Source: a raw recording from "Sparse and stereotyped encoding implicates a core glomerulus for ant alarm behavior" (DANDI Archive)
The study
The authors image odour-evoked calcium signals in the antennal lobe, the brain's first smell centre, of living clonal raider ants (Ooceraea biroi). They ask how alarm pheromones are represented across glomeruli and how alike this is between individuals.

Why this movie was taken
It is one of many recordings with alarm pheromones, general odorants or paraffin oil (negative control). Here a worker, 98-104 days into adulthood (subject ant1-m4-d27-y2022), got the general odorant isopropanol, undiluted, from 2.3 to 7.3 s. Olfactory sensory neurons express GCaMP6s (ObirOrco-QF2, 15xQUAS-GCaMP6s), brighter as calcium rises. Right antennal lobe, two-photon; up is lateral, right anterior, but the picture may be rotated or mirrored. Left panel: fluorescence, dim planes brightened. Right panel: rise over the first two volumes, black 0% or less to white +150%; falls are not shown. Both project 8 of 33 planes, 15 µm apart (35-140 µm deep), so depth is lost. 40 volumes, about 1.2 s apart, 0-47.18 s; 0.385 µm per pixel. Sideways movement was cancelled per plane; depth drift and bleaching were not corrected, and movement or drift can cause speckle, patches or bright edges at right. Nobody chose it for its content; it may be uneventful.

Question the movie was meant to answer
Does the calcium signal in the antennal lobe change around the isopropanol stimulus, and if so where, when and for how long?

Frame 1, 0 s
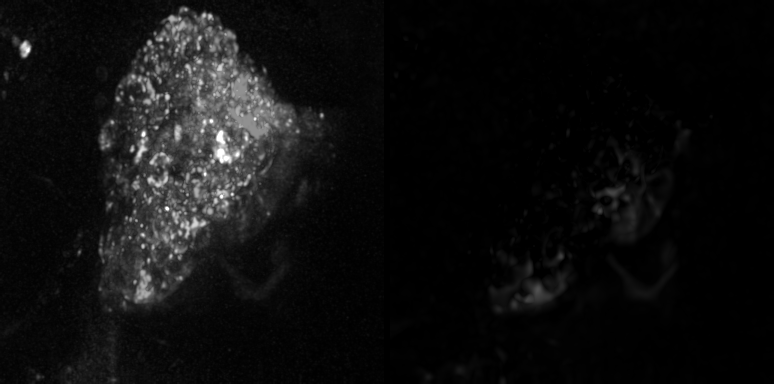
The antennal lobe is at rest before the odour, its sensory axon terminals carrying only baseline calcium. Each olfactory sensory neuron sends an axon from the antenna to a glomerulus, where it synapses with projection neurons and local interneurons. In other insects, neurons sharing a receptor generally converge on the same glomerulus, so an odour is read out as a combination of active glomeruli; clonal raider ants have about 500. Because GCaMP6s is driven through Orco, the signal reports calcium in sensory axons, mostly presynaptic, rather than in the interneurons or projection neurons they contact.

Resting fluorescence fills the lobe with bright puncta, probably axonal swellings and terminals, and in places they form rings, as expected if terminals line a glomerulus's rim. Stacked depths overlap, so single glomeruli are hard to separate.

Isopropanol, arriving at 2.3 s, tests which sensory channels this small alcohol recruits and for how long. The faint rises already seen in a central cluster, the dimmer tissue beside it and one end of the lobe cannot be odour-evoked. This volume is half its own baseline, so they mean these places were brighter now than in the next volume, through spontaneous activity, early settling or slight movement.

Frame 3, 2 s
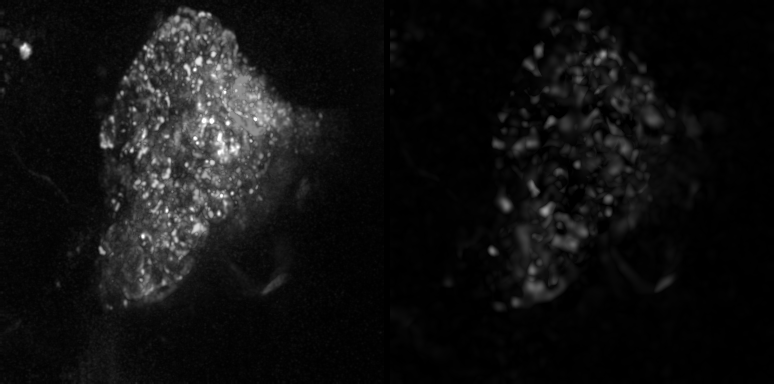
The sensory axons show no clear odour response yet; the brain has more likely shifted in depth just as isopropanol was switched on. The two earlier volumes, which set the baseline, resembled each other across most of the lobe, although a strand beyond it had already changed from a V to a short rod, so some tissue was moving before the odour. This volume, starting about 0.1 s after odour onset, shows rises scattered across nearly the whole lobe. They are mostly the size of single axonal swellings or small clusters, with dark gaps between them, rather than filling a few discrete glomeruli.

The resting anatomy changed too: the ring-like terminals on one side and the bright end cluster are largely lost, other puncta replace them, and a thin fibre outside the lobe shows more of its length. Calcium entry would brighten existing terminals, not swap one set for another, so different tissue has probably moved into the imaged planes. The ant may have flinched at the puff or moved by chance. In a separate trial on this ant, a similarly widespread change came at the same moment with paraffin oil alone, so isopropanol itself is not needed for it. A weak early response could be hidden underneath, and should appear as whole glomeruli brightening and staying bright.

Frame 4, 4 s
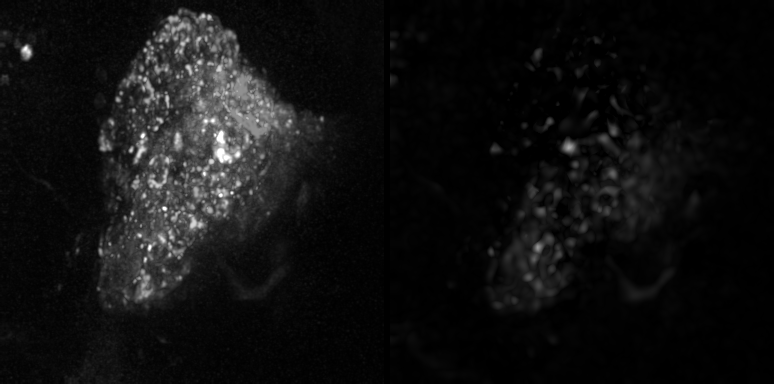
The sensory axons still show no clear isopropanol response about two seconds into the odour, and the brain seems to be partly settling back after its shift. Most of the scattered rises in the upper half of the lobe have faded and others have appeared in new places, too unstable for glomeruli driven by a steady odour. Ring-like terminals and a bright cluster at the lower end are visible again, and the strand beyond the lobe has resumed nearly the V shape it had at 0 s. The return is incomplete, because raised signal remains across the lower half of the lobe and, faint and diffuse, in the dimmer tissue beside it.

One small ring of raised signal could be terminals around a single glomerulus, making it a candidate for odour-evoked calcium entry. However, the same site was already faintly raised at 0 s, before the odour, and displaced tissue could produce the same pattern. The test is whether this ring stays bright until about 7 s and then decays.

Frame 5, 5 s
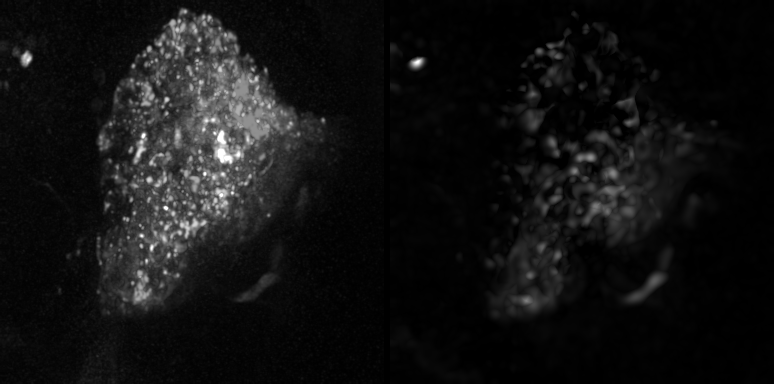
The brain is still moving, about 2.5 s into the odour, so most of the apparent activity in the sensory axons cannot be separated from displaced tissue. My suggestion that it was settling back now looks premature: the isolated bright body beyond the lobe has moved about 4 µm, giving a strong apparent rise, which points to displacement rather than calcium entry. The strand has become an oblique rod again, but it took a similar form at 1 s, before the odour, so it says little about a response.

On the lobe's edge facing the isolated body, a compact, glomerulus-sized patch has newly appeared, about 25% above baseline. Calcium entering the terminals of one glomerulus could produce it, as could the local shift that moved the body nearby.

In the central region, raised signal is broader and extends into the dimmer tissue beside it. The candidate ring has not stayed intact: its site is still raised, but irregular and merging with neighbouring patches. Persistence of either site once the anatomy steadies would favour a response.

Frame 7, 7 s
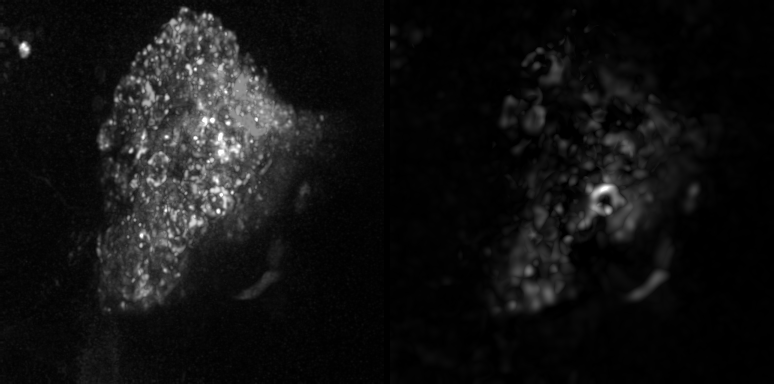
Sensory axons on the lobe's edge facing the isolated body now give the best candidate for an isopropanol response. The patch that appeared at 5 s is about 8 µm across and holds its place through 6 and 7 s at roughly 30% above baseline, with a weaker patch growing beside it. The isolated body has meanwhile gone back to its resting position and lost its apparent rise, so the patch does not simply follow it. Calcium held up in the terminals of one or two glomeruli during the odour fits, although a local depth offset is still possible.

The strongest rise lies elsewhere, just as the odour is switching off: the irregular central patches became a broken ring around 6 s and are now a sharp, nearly closed ring. Terminals lining a glomerulus could produce this as calcium builds up, but displacement explains it better. The site was faintly raised before the odour, and a ring of terminals has emerged where puncta were arranged differently, while fluorescence there has fallen slightly since 5 s. The solid bright cluster nearby has also broken into puncta, so a rim has probably moved into view.

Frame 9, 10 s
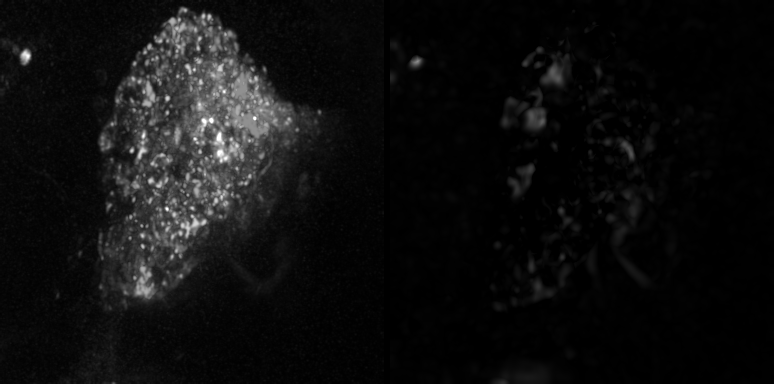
Most of the apparent activity collapses just after isopropanol ends, as the brain moves back toward its resting depth, but the patch facing the isolated body outlasts it. The ring was already reduced to fragments by 8 s, abruptly for GCaMP6s, which usually clears over a second or more, so a displaced rim still explains it better. By 10 s the rod beside the lobe has given way to the faint V-shaped strand, and the lower-lobe and diffuse rises have largely faded.

On the edge facing the isolated body, the main patch dips to about 20% above baseline at 8 s and reaches nearly 40% at 10 s, more than 2 s after odour offset. Its neighbour stays raised more weakly, and another patch appears further along. Persistence while the rest of the lobe quietens is what lingering presynaptic calcium in one or two glomeruli would give. The isolated body has shifted again at 10 s, which could be adding to the signal, but the main patch was also raised at 6-8 s, when that body lay at its resting position. A local displacement therefore looks less likely, though not excluded.

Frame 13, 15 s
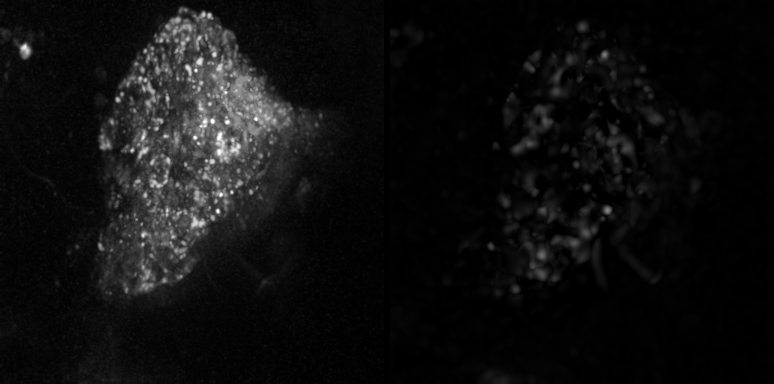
The glomerulus-sized patch on the lobe's edge now looks like a slow decay of calcium in sensory axons, and remains the best candidate for an isopropanol response. It peaks at about 40% above baseline at 11 s, drops to about 24% at 12-13 s and is still near 18% at 15 s, almost 8 s after odour offset. The isolated body's apparent rise vanishes by 12 s, so one local displacement does not explain both. Slow presynaptic calcium clearance or lingering odour could sustain the patch. A lasting local depth offset could too, but the rest of the lobe has been close to its resting pattern at 12-13 s. The neighbouring patch also stays weakly raised throughout, whereas the one further along is less distinct.

By 15 s the brain has probably shifted again. Scattered rises spread across the lobe, the bright end cluster is lost, and the V-shaped strand, which had brightened at 11-13 s, fades. This resembles the change at odour onset but comes nearly 8 s after offset, so such shifts need no puff. The main patch now has a dark centre, probably because the planes sample different tissue.

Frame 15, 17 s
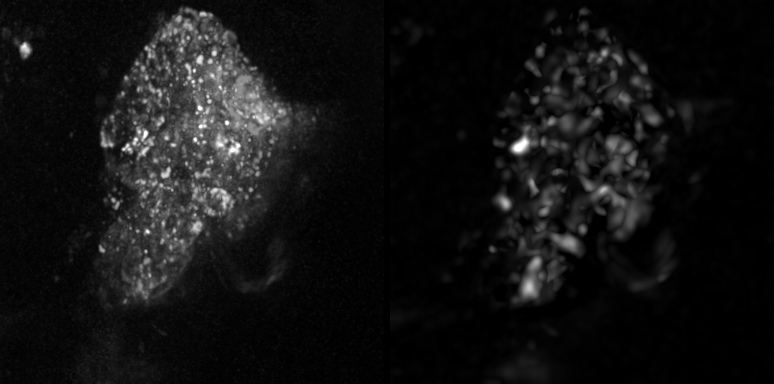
The brain makes its largest shift so far about 10 s after isopropanol ends, too late and too widespread to be a simple odour response in the sensory axons. At 16 s most of the scattered rises had faded and the V-shaped strand had returned, so the 15 s displacement was brief. One volume later, raised signal fills much of the lobe. The strand has become a broad, curved hook, and the thin fibre beyond the opposite edge is lost. Ring-like terminals appear near the lobe's notch, at the site of the 7 s ring, which shows that displacement alone can bring such a ring into view. Different tissue has evidently entered the planes, perhaps as muscles or gut near the brain contracted, though neither is visible.

The strongest rise is a compact patch near the edge facing the isolated body. It lies just beside the earlier candidate but is separate from it, had brightened at 16 s while its surroundings quietened, and overlies a new cluster of bright terminals, so displacement fits best. The earlier candidate itself keeps fading, to about 14% above baseline, even as the lobe surges around it.

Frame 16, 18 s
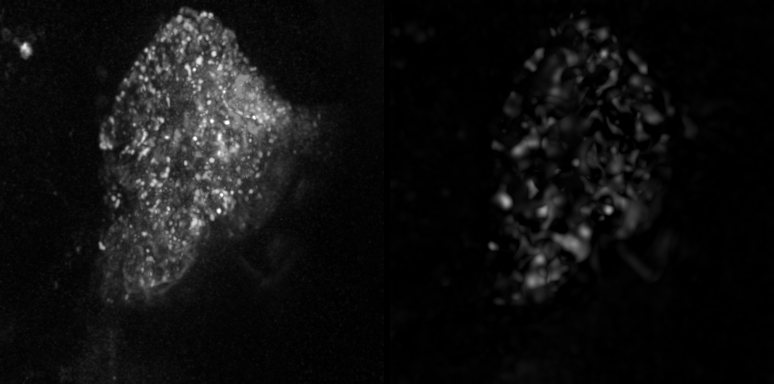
The brain is probably moving partway back toward its earlier depth, so most of the apparent activity in the sensory axons recedes within a single volume. The broad hook beyond the lobe shrinks to a faint V-shaped strand, and the ring-like terminals beside the notch give way to separate puncta. Rises in the central lobe and in the dimmer tissue next to it weaken together. Calcium clearance alone would dim the terminals without rearranging them or reshaping the strand.

The strongest patch, near the edge facing the isolated body, falls sharply and becomes an elongated smear as the bright terminal cluster there disperses. That weakens the case for spontaneous calcium entry, although some calcium decay could contribute. A compact patch further along that edge and an elongated one beside the notch keep their places. They could be sustained calcium in a few glomeruli, but a residual depth offset could also hold them up, and neither is clearly linked to isopropanol, which ended about 11 s ago.

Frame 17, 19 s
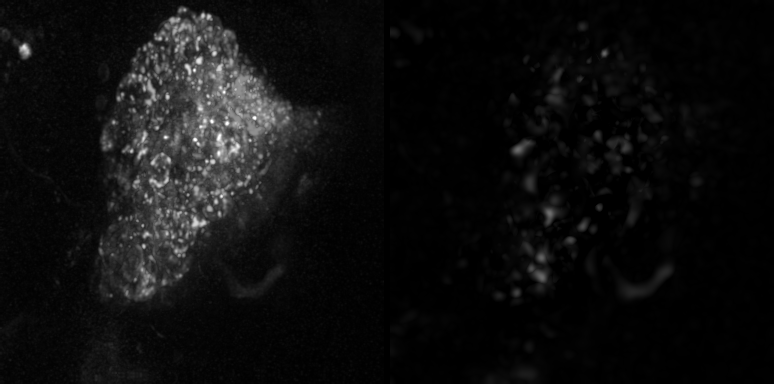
The brain appears to be settling close to its resting depth, and most of the apparent activity in the sensory axons goes with the displacement. Ring-like terminals, the bright cluster at the lower end and the thin fibre beyond the lobe are all visible again, much as before the odour, while rises fade across the lobe. The elongated patch beside the notch is lost and the compact one further along the edge is gone, with only a dimmer patch nearby, so sustained calcium, which I allowed for both at 18 s, now looks unlikely.

The strand beyond the lobe, however, has brightened into a broad curve. Either the return is incomplete or the strand moves partly on its own, making it a poorer gauge of the lobe's depth than I assumed.

The patch near the edge facing the isolated body survives, dimmer but compact, alongside small rises in the lower lobe. Lingering or spontaneous calcium in a few terminals remains possible there, but nothing ties it to isopropanol, about 12 s after offset.

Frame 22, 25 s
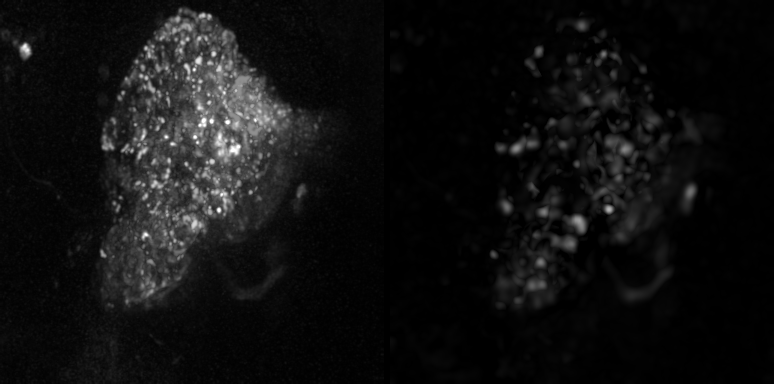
The brain keeps shifting rather than settling, and about 18 s after isopropanol ended another abrupt displacement spreads apparent rises across the lobe. Sensory axons looked relatively quiet at 22-24 s, especially in the upper lobe, then raised patches filled much of it within one volume. The terminals were rearranged too: the lower-end cluster, visible at 22-24 s, dispersed, and a dim body beyond the notch became compact and bright, so different tissue probably entered the planes.

The strand was brightest at 24 s, while the lobe was quiet, and faded as the lobe surged. This supports my suspicion that it moves partly independently and gauges lobe depth poorly.

Two patches beside the notch appear at 21 s, vanish at 22-23 s and return larger at 25 s, as if the brain revisits similar depths; calcium could contribute. On the edge facing the isolated body, the row of rises at 25 s lies over the terminals that surged at 17 s and probably reflects displacement. The separate patch raised from 5 s onward, the best odour candidate, had decayed to baseline by 21 s and does not return with this shift. A simple depth offset should have brought it back, so lingering calcium looks more likely there.

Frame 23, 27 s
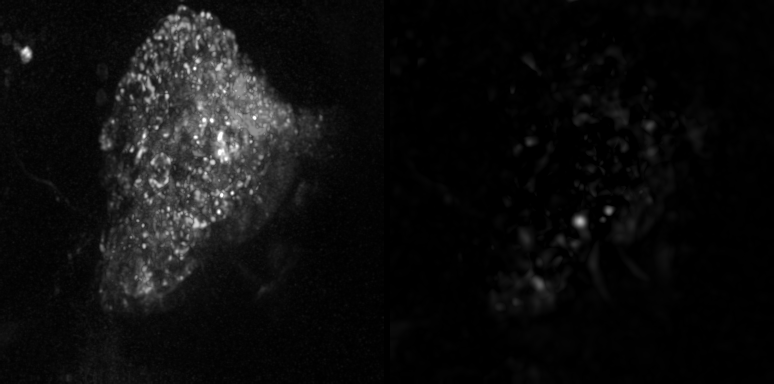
The brain springs back toward its resting depth within one volume, so most of the apparent activity in the sensory axons collapses about 19 s after isopropanol ended. A ring-like group of terminals in the mid-lobe, the lower-end cluster and the thin fibre beyond the edge show again, while the dim body beyond the notch and the strand both fade. Simple calcium clearance would not rearrange anatomy like this.

Two compact rises beside the notch are the exception. They stay in place, the larger tightening from an irregular patch into a round one, and each overlies bright terminals. At 25 s I suggested that the brain was revisiting similar depths, but that explains them less well now that the surrounding tissue has changed. Spontaneous calcium entry into a few axon terminals is plausible, though very bright puncta could still exaggerate a small remaining offset. Their absence at 22-23 s argues against a response lasting since the odour. The row of rises facing the isolated body is nearly gone, as expected if it was displaced tissue.

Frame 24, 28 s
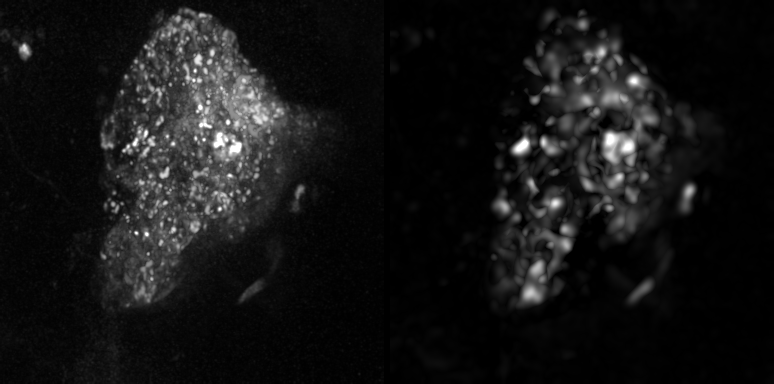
The brain is displaced again, about 21 s after isopropanol ended, so the apparent activity that returns across the sensory axons is mostly different tissue entering the planes. Within one volume, rises spread through nearly the whole lobe. The mid-lobe ring of terminals gives way to separate puncta, the thin fibre beyond the edge nearly vanishes, and the compact body beyond the notch reappears much as at 25 s. This time the strand brightens with the lobe, as a short oblique rod, so its relation to lobe movement is inconsistent.

The larger compact rise beside the notch disappears and only a faint remnant of the smaller survives. GCaMP6s usually clears more slowly, so spontaneous calcium entry, which I favoured at 27 s, now looks less likely than bright terminals passing through the planes.

The strongest rise covers a bright mid-lobe cluster that was already visible but has now broadened into several lobes. Calcium entry could add to it, but the changed shape favours displacement.

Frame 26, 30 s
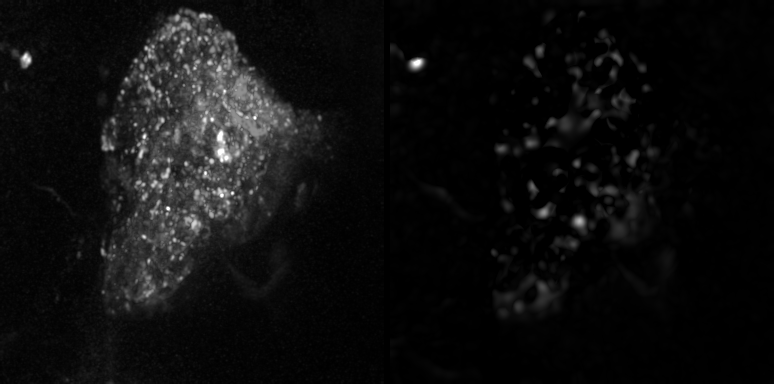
The brain holds its displaced position for about one more volume, then springs back, so the apparent activity across the sensory axons again looks mostly mechanical, about 22 s after isopropanol ended. At 29 s nearly all the rises keep their 28 s shapes while the strand bends into a curve. By 30 s most have collapsed together, the thin fibre beyond the edge has returned, and the strand and the body beyond the notch have faded.

The broad mid-lobe cluster narrows to a compact, still bright group of terminals with no remaining rise. Calcium clearance alone should dim it without changing its shape, so this strengthens the displacement reading at 28 s.

The return is incomplete or uneven: the isolated body now gives the strongest rise while the lobe is quiet, so it too probably moves partly independently. A compact rise beside the notch, near the earlier pair, and a broken ring at the lower end could be spontaneous calcium or residual offset. Neither can be tied to the odour.

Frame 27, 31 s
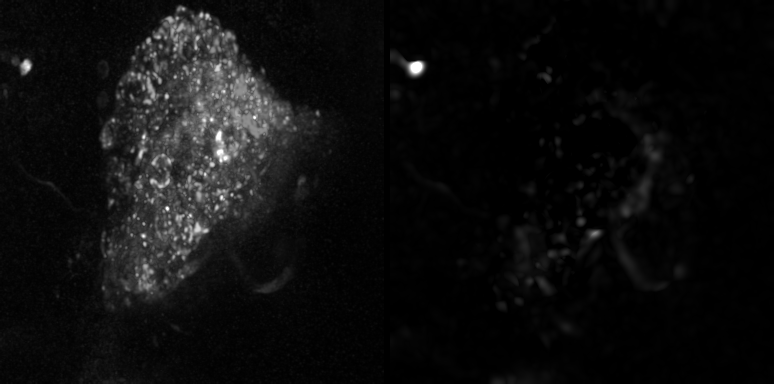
The brain moves back toward its resting depth about 24 s after isopropanol ended, and the sensory axons then show few apparent rises. Ring-like terminals reappear in the mid-lobe and along the upper edge, much as before the odour, while nearly all the rises in the upper lobe vanish. No widespread response outlasting the odour is visible. The quiet is weaker evidence than it looks, because the lobe as a whole is now more than 10% dimmer than at the start, probably in part through bleaching, and small calcium rises could be hidden under that loss.

Both 30 s candidates fail to persist: the compact rise beside the notch shrinks to a dim dot, and the broken ring at the lower end breaks up. A new elongated rise on the notch's edge overlies freshly appearing bright tissue, so displacement probably explains it too.

The return is not uniform. The strand broadens into a curve with a faint rise extending along the dimmer tissue, and the isolated body brightens further while the lobe quietens. That body now lies about 7 µm from its resting position relative to the lobe, so its rise comes largely from independent movement.

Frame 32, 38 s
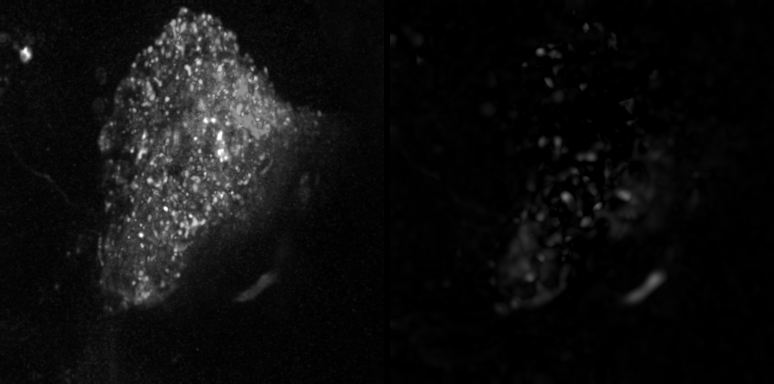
The brain now makes smaller, back-and-forth shifts, about 24-30 s after isopropanol ended, with no coordinated response across the sensory axons. A round rise beside the notch is present at 33 s, gone at 34 s and back at 35 s, while an elongated one on the notch's edge seen at 31-33 s returns at 36 s. Such alternation is too abrupt for simple GCaMP6s clearance and fits the planes revisiting similar depths.

The isolated body moves most of the way back between 31 and 33 s just as its strong rise collapses, which supports displacement rather than a signal change of its own.

At 38 s the curved strand becomes an oblique rod and scattered rises appear in the upper lobe, but the mid-lobe ring of terminals and the thin fibre both remain visible, so the lobe itself has moved little. This again suggests that the strand moves partly on its own. A compact mid-lobe spot and a diffuse lower-lobe patch span 36-38 s. Spontaneous calcium entry is possible there, but two volumes of persistence cannot exclude a depth offset.

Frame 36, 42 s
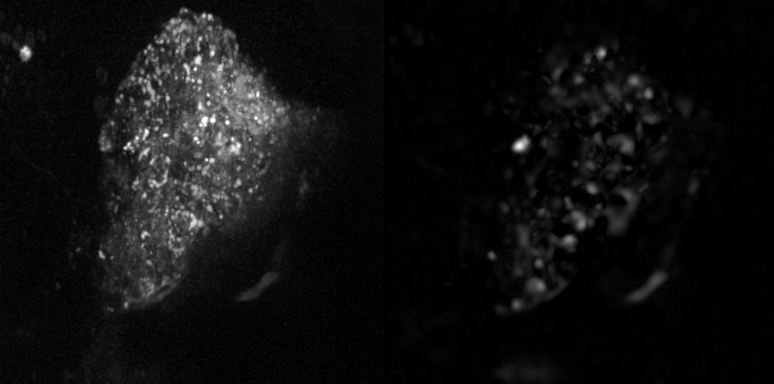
The brain keeps revisiting similar depths, then is displaced more widely at 42 s, about 35 s after isopropanol ended, so most apparent activity in the sensory axons still looks mechanical. The scattered upper-lobe rises at 38 s change at 39-40 s and return at 41 s in much the same shapes and places. Independent calcium events would be unlikely to recur so closely, whereas terminals re-entering the planes would. A broad surge beside the notch lasts only the 39 s volume and includes a ring of terminals at the site of the 7 s ring, arranged much as it was then. That ring therefore recurs without odour, which weakens it further as a response. The diffuse lower-lobe patch breaks into puncta, so its calcium reading weakens too.

The compact mid-lobe spot is steadier: it holds its place through 41 s despite those shifts. Spontaneous calcium in a few terminals remains possible, although it is lost at 42 s as rises spread widely and the strand returns to a rod. The strongest new rise, at the edge facing the isolated body, overlies newly bright puncta, so displacement is likely; nothing ties it to isopropanol.

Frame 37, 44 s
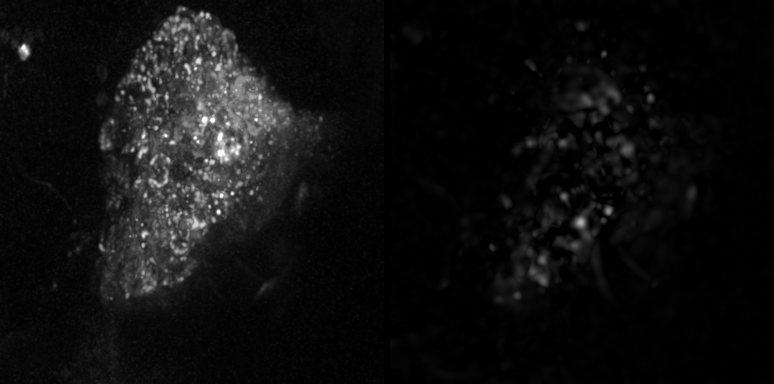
The brain springs partway back toward its resting depth about 36 s after isopropanol ended, and the apparent activity in the sensory axons collapses and rearranges with it. The mid-lobe ring of terminals and the thin fibre beyond the edge reappear, while the rod shrinks to a faint V-shaped strand. The strongest 42 s rise, on the edge facing the isolated body, almost disappears as its bright puncta disperse, which supports displaced tissue there. The broad rise beside the notch goes too. A new diffuse rise in the upper-central lobe and faint streaks beyond the notch suggest that the return is incomplete.

One patch near the notch keeps its place through this change and tightens from an irregular shape into a round one, over terminals bright in both volumes. Spontaneous calcium entry is possible, but a similar patch at 27 s vanished one volume later, so two volumes prove little. A smaller spot beside it overlies newly bright puncta, so displacement is likelier there.

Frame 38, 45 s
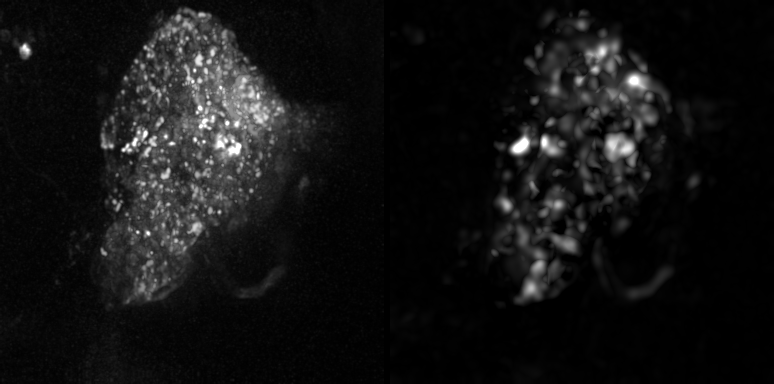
The brain is displaced again, about 38 s after isopropanol ended, in one of the largest shifts of the recording, so the apparent activity spreading through the sensory axons is mostly new tissue entering the planes. The mid-lobe ring of terminals disappears and the thin fibre beyond the edge fades, while the strand becomes a broad, curved hook, much as at 17 s. The isolated body barely changes, again suggesting that it does not simply follow the lobe.

The strongest rise, on the edge facing that body, overlies a newly bright cluster of terminals. A strong patch near this edge also accompanied the hook at 17 s, so its recurrence further favours displacement over spontaneous calcium there. The separate patch that was raised from 5 s in the odour period gains only about 8%, so even a shift this large does not reproduce it. The mid-lobe cluster broadens into several lobes, as at 28 s, again fitting a revisited depth.

The round patch near the notch is lost within one volume, faster than GCaMP6s usually clears, so the calcium reading I allowed at 44 s weakens. Real calcium changes could be hidden here, but none is tied to the odour.

